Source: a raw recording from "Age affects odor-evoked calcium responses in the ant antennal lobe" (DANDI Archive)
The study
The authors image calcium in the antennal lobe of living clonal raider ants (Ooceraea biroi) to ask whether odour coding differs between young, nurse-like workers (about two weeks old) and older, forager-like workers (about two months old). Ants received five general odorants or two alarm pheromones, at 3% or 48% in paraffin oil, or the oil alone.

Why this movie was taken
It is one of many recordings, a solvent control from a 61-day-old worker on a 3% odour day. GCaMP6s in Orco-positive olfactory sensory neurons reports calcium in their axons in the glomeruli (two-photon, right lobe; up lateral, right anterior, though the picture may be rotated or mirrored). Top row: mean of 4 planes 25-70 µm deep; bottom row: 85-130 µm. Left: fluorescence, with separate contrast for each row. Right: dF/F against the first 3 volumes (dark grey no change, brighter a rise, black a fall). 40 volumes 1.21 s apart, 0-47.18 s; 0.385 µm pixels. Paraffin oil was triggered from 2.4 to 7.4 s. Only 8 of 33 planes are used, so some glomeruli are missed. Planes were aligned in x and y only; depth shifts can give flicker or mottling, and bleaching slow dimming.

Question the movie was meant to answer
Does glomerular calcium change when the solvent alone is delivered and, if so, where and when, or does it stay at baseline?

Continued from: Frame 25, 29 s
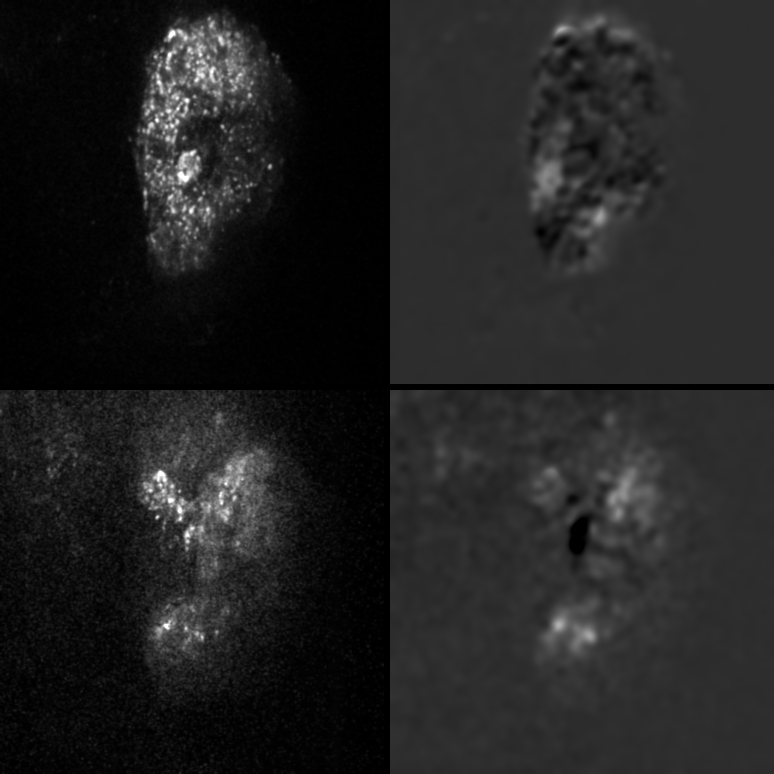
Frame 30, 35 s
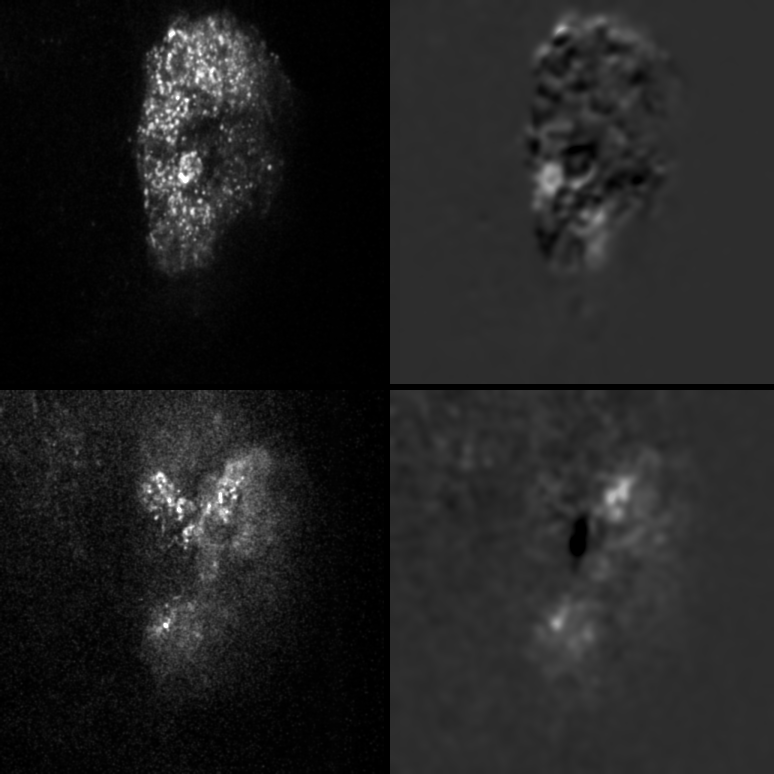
The receptor axons still show no solvent response nearly 28 s after valve closure, and the lobe keeps swinging between positions. The inner band at the shallow tapered end returns by 30 s, weakens at 33 s and is back at 34-35 s; opposed dark and bright arcs again mark the central glomerulus's displaced rim from 30 s onward. The beaded deep cluster flickers weakly and is near baseline by 35 s.

The three persistent candidates now diverge. The newer stretch of the deep branch jumps to about 60% by 30 s and joins the original spot in a compact patch that lasts through the swing, so either sustained local calcium or axons lastingly shifted into the planes could explain it. The lower deep beads fade into a diffuse patch with one bright point, which fits drift or a waning spontaneous rise. The shallow margin patch dims, then rounds up sharply at 34 s, to nearly 60%, with a slightly darker centre. That shape resembles a glomerulus with a terminal-rich rim, but its brightening coincides with the lobe's swing, so spontaneous calcium is only a possibility.

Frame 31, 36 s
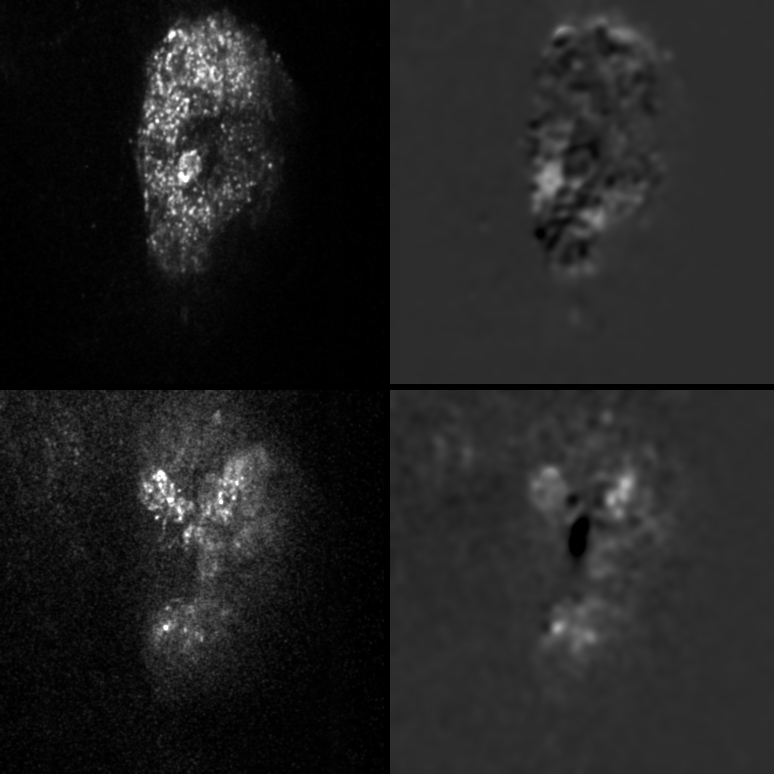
The receptor axons still show no solvent response almost 29 s after valve closure; the lobe appears to have swung back toward the position it held around 16-17 s. Within one volume the beaded deep cluster goes from near baseline to a smooth rise across its rounded outline, the most glomerulus-like shape it has taken. A spontaneous burst in its axons could do this, but the junction beside it darkens further and loses its streak in the raw signal, while a faint strand reappears beyond the shallow tapered end, as at 17 s. Axons moving in depth explain all three together.

The tapered-end band shrinks and the central glomerulus's opposed arcs weaken, again as the tissue shifts. The lower deep beads regain several puncta, so the fading I read as a possibly waning calcium rise was probably at least partly positional. The branch spot and shallow margin patch persist through the swing, leaving slow spontaneous calcium or lasting drift unresolved.

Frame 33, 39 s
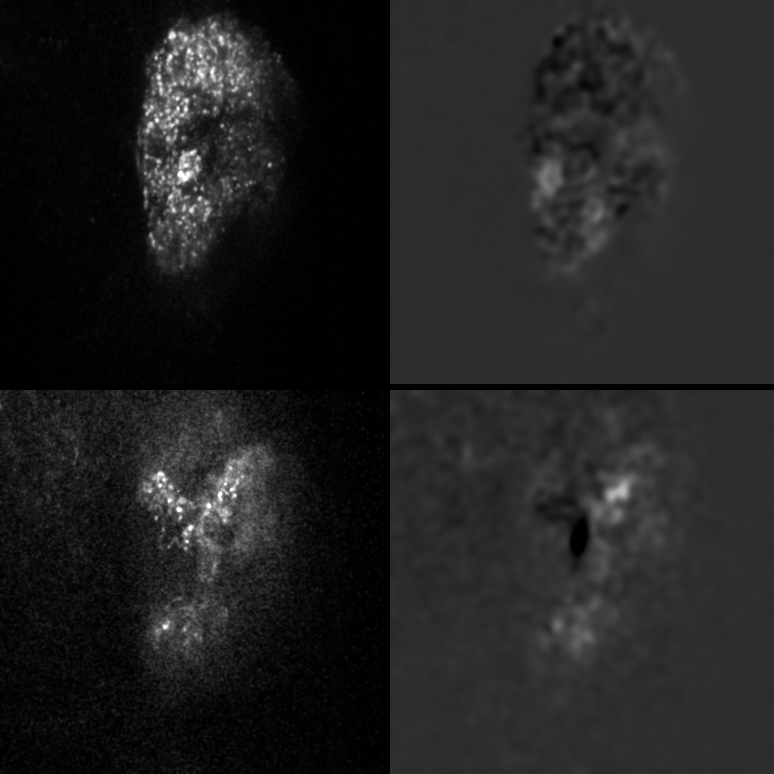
The receptor axons still show no solvent response, about 31 s after valve closure, and the lobe moves unevenly through two large shifts. At 38 s the deeper axons hold their 36 s arrangement, but the shallow lobe has already swung back: the inner band at the tapered end, the dark neighbouring margin and the central glomerulus's opposed arcs all return, much as at 23 s. By 39 s the shallow lobe shifts again, toward its arrangement at the start of the recording, and the blunt end darkens broadly while the tapered end returns toward baseline. That suggests tilt more than bleaching, since bleaching is gradual.

The beaded deep cluster keeps a weaker rise at 38 s, then loses it by 39 s, and its inner part falls below baseline. GCaMP6s would not usually clear that fast, and the cluster's raw outline thins while beads sharpen toward the junction, so different axons have probably entered the planes. The junction stays strongly dark throughout, so the two can change separately.

The branch spot and shallow margin patch again survive, though the patch is narrower, and the lower deep beads dim. Slow spontaneous calcium remains possible there, without any link to solvent.

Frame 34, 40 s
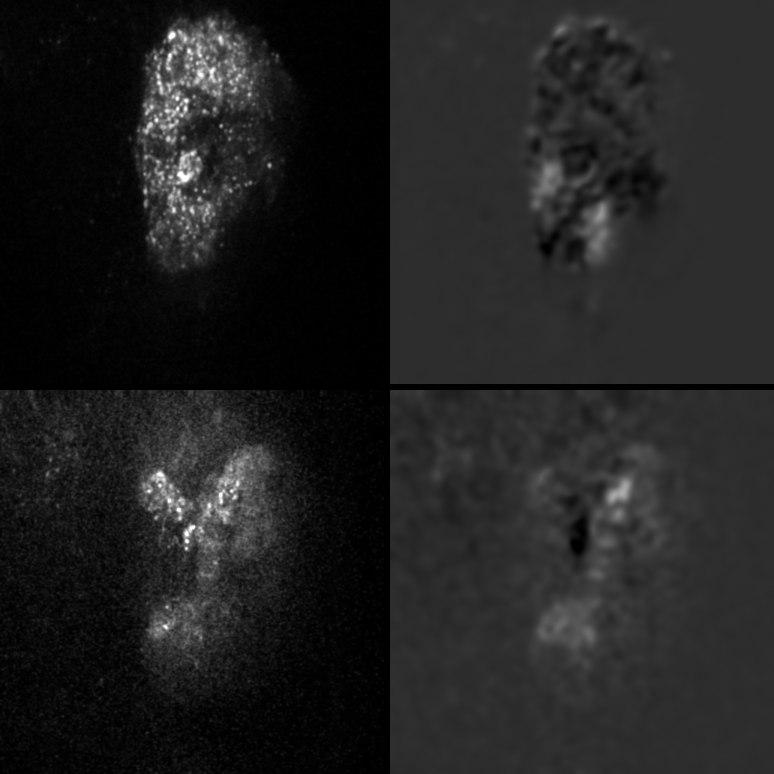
The receptor axons still show no solvent response almost 33 s after valve closure, and the lobe appears to have swung back into the position seen at 15, 23, 27 and 34-35 s. Within one volume, the inner margin of the shallow tapered end brightens into a band, while the neighbouring margin and the opposite corner darken. The central glomerulus again carries a dark arc facing a bright one, as its terminal-rich rim would if displaced. The blunt end's broad darkening partly lifts, which supports tilt over bleaching.

Deeper, the beaded cluster's inner dark patch shrinks and its raw outline fills in, but the cluster stays near baseline and the junction remains dark. The lower deep beads merge into a smoother, rounded rise, so the dimming I noted at 39 s was not a lasting decay. The branch spot and shallow margin patch barely change; slow spontaneous calcium or lasting drift could sustain both.

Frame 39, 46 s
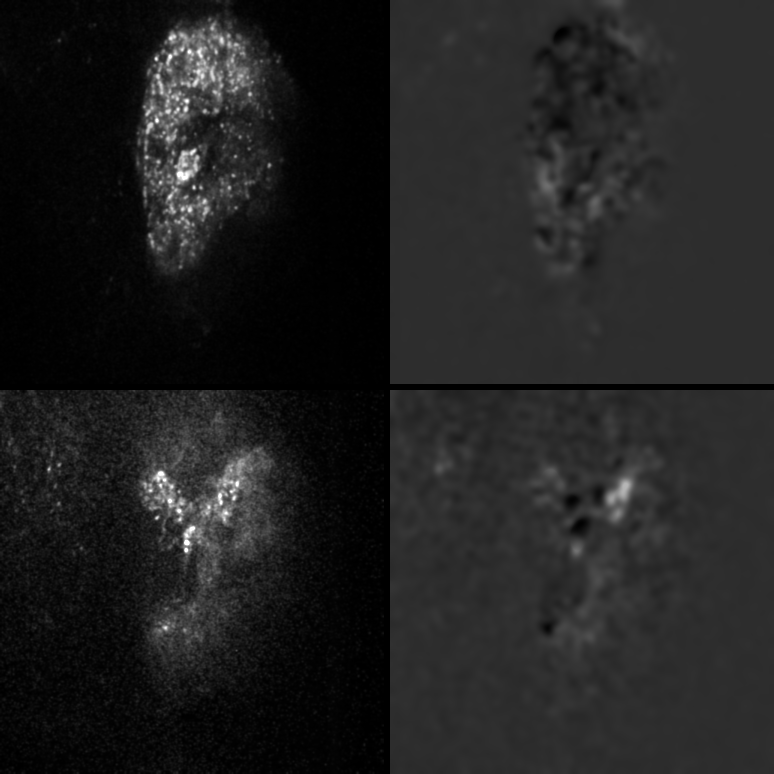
The receptor axons still show no solvent response nearly 39 s after valve closure. The lobe wobbles until 45 s, as the tapered-end band and the beaded deep cluster flicker. Meanwhile the deep junction, dark since about 16 s, recovers most of the way to baseline at 41-42 s as its beads return in the raw signal, which displaced axons would produce. By 46 s the shallow lobe shifts within one volume to a position close to that of the first two volumes: the band is gone, the blunt end darkens broadly again, and the central glomerulus becomes a filled cluster of puncta without its opposed arcs, as at 1 s. Around the junction only separate dark spots remain, beside a small bright one.

The lower deep beads weaken by 44 s, then lose most of their rise, with a dark spot opening at one edge. The shallow margin patch dims and breaks into a thin speckled streak. Both fade as the tissue nears its starting position, which favours drift over slow spontaneous calcium. The branch spot alone survives clearly, so sustained local calcium remains possible there. Its rise began around valve opening, but it has not decayed since closure, so it does not behave like a simple solvent response.

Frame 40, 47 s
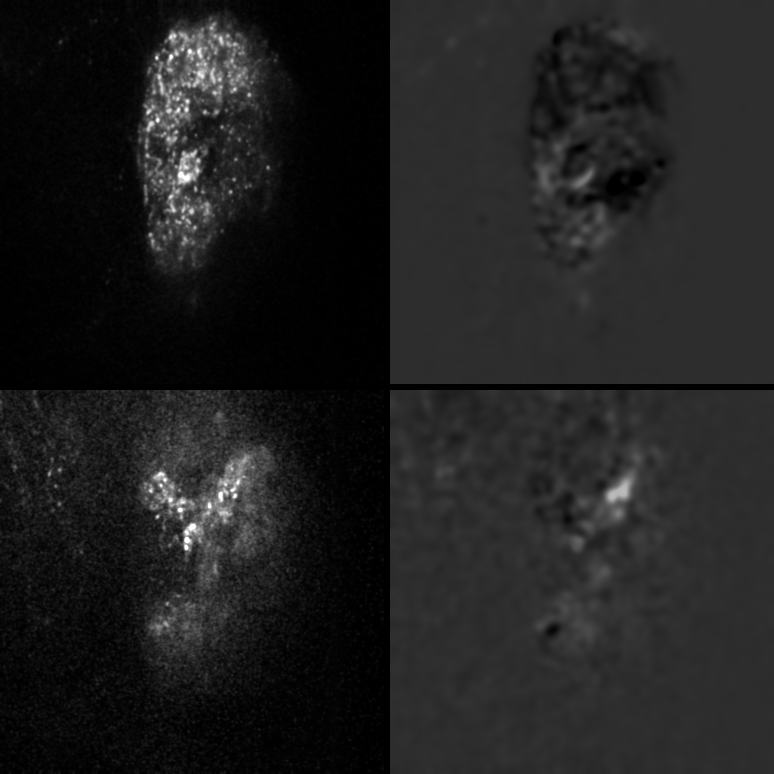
The recording ends almost 40 s after valve closure with the receptor axons showing no convincing solvent response and the lobe displaced once more. Within one volume, the central glomerulus regains its opposed dark and bright arcs, and a broad dark patch opens between it and the neighbouring margin. Presynaptic inhibition could lower terminal calcium there, but the arcs appearing alongside make moving tissue likelier. The blunt end stays dark while the arcs return, a combination not seen before, so the lobe probably tilts and deforms in several directions instead of swinging between a few fixed positions.

Deeper, the junction's dark spots mostly fade as its beads shift, so its long darkening was not simply bleaching. The branch spot persists and becomes more solid, about 40% above baseline at its original site and 60% at the newer one, leaving sustained local calcium possible there.

Overall, the sampled glomeruli give no rise that follows the solvent pulse and then decays. The branch is the one site whose onset falls near the pulse, but movement could explain it or hide a weak response elsewhere, and the unsampled planes remain untested.

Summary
Clonal raider ant olfactory sensory neurons send Orco-dependent receptor signals along antennal axons to glomeruli, where firing admits calcium and GCaMP6s brightens. At 0-2 s, before solvent could act, the lobe already shows mottled, mixed-sign dF/F, probably because the tissue moves in depth; the change from 1 to 2 s is the largest between any two volumes. While the paraffin oil valve is open (2.4-7.4 s), a patch at the shallow tapered end brightens weakly at 5 s and halves at 6 s. A spot on the deep branch, already rising between 1 and 2 s, reaches about 35% at 5 s and stays roughly 30-50% above baseline to the end, without decaying. From about 8 s the lobe repeatedly shifts or deforms: the deep junction darkens, the beaded cluster rises and falls, and opposed arcs cross the central glomerulus. A shallow margin patch begins at 10 s, peaks near 60% at 34 s and fades by 47 s; the lower deep beads also wane. The junction recovers at 41-42 s, so its darkening was largely positional. Only the deep branch stays clearly raised.

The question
The movie answers the question partly: the sampled glomeruli show no rise that starts with the solvent and decays after it. The branch spot carries most weight. Its onset falls close to valve opening, but it starts before solvent could arrive, does not decay in 40 s, and gains beads in the raw signal, so moving axons or sustained local calcium are likelier than a solvent response. Two other ants given oil alone, and this ant given 3% 4-methyl-3-heptanone, show no comparable sustained rise, so it is not a consistent effect of the delivery. The brief patches at 8 and 10 s fade within about a volume, and most later changes follow tissue position. The lobe does not simply stay flat, however. Movement could hide a small or brief response, arrival at the antenna was not measured, most planes are missing, and one trial cannot establish a rule for solvent. In honeybees, clean air alone drives glomeruli [PMC8691435], so airflow would need its own control.

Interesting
1. The central glomerulus has a bright rim in most volumes but fills with puncta at 1 and 46 s, when the shallow lobe lies in a similar position. Its receptor terminals may concentrate in an outer layer, as in honeybees [PMC4148592]. I am moderately confident about the rim, less about its cause. A fine z-stack with a calcium-independent membrane label and a synaptic marker would separate innervation from resting calcium.

2. The deep branch rise has two stages: an upper spot from 4-5 s, and an adjacent stretch about 5 µm away that appears around 25 s and exceeds 60% by 30 s, with more beads in the raw signal. Sustained calcium is possible, but axons moving into the planes are at least as likely; confidence is low. Full-volume registration, a second calcium-independent fluorophore and trials without airflow would test this.

3. The lobe's irregular shifts, sometimes completed within a volume, may reflect muscle contraction or hemolymph pumping. I am fairly confident about movement, but not its source. Faster imaging with simultaneous filming of the head and antennae, or muscle paralysis, could identify it.

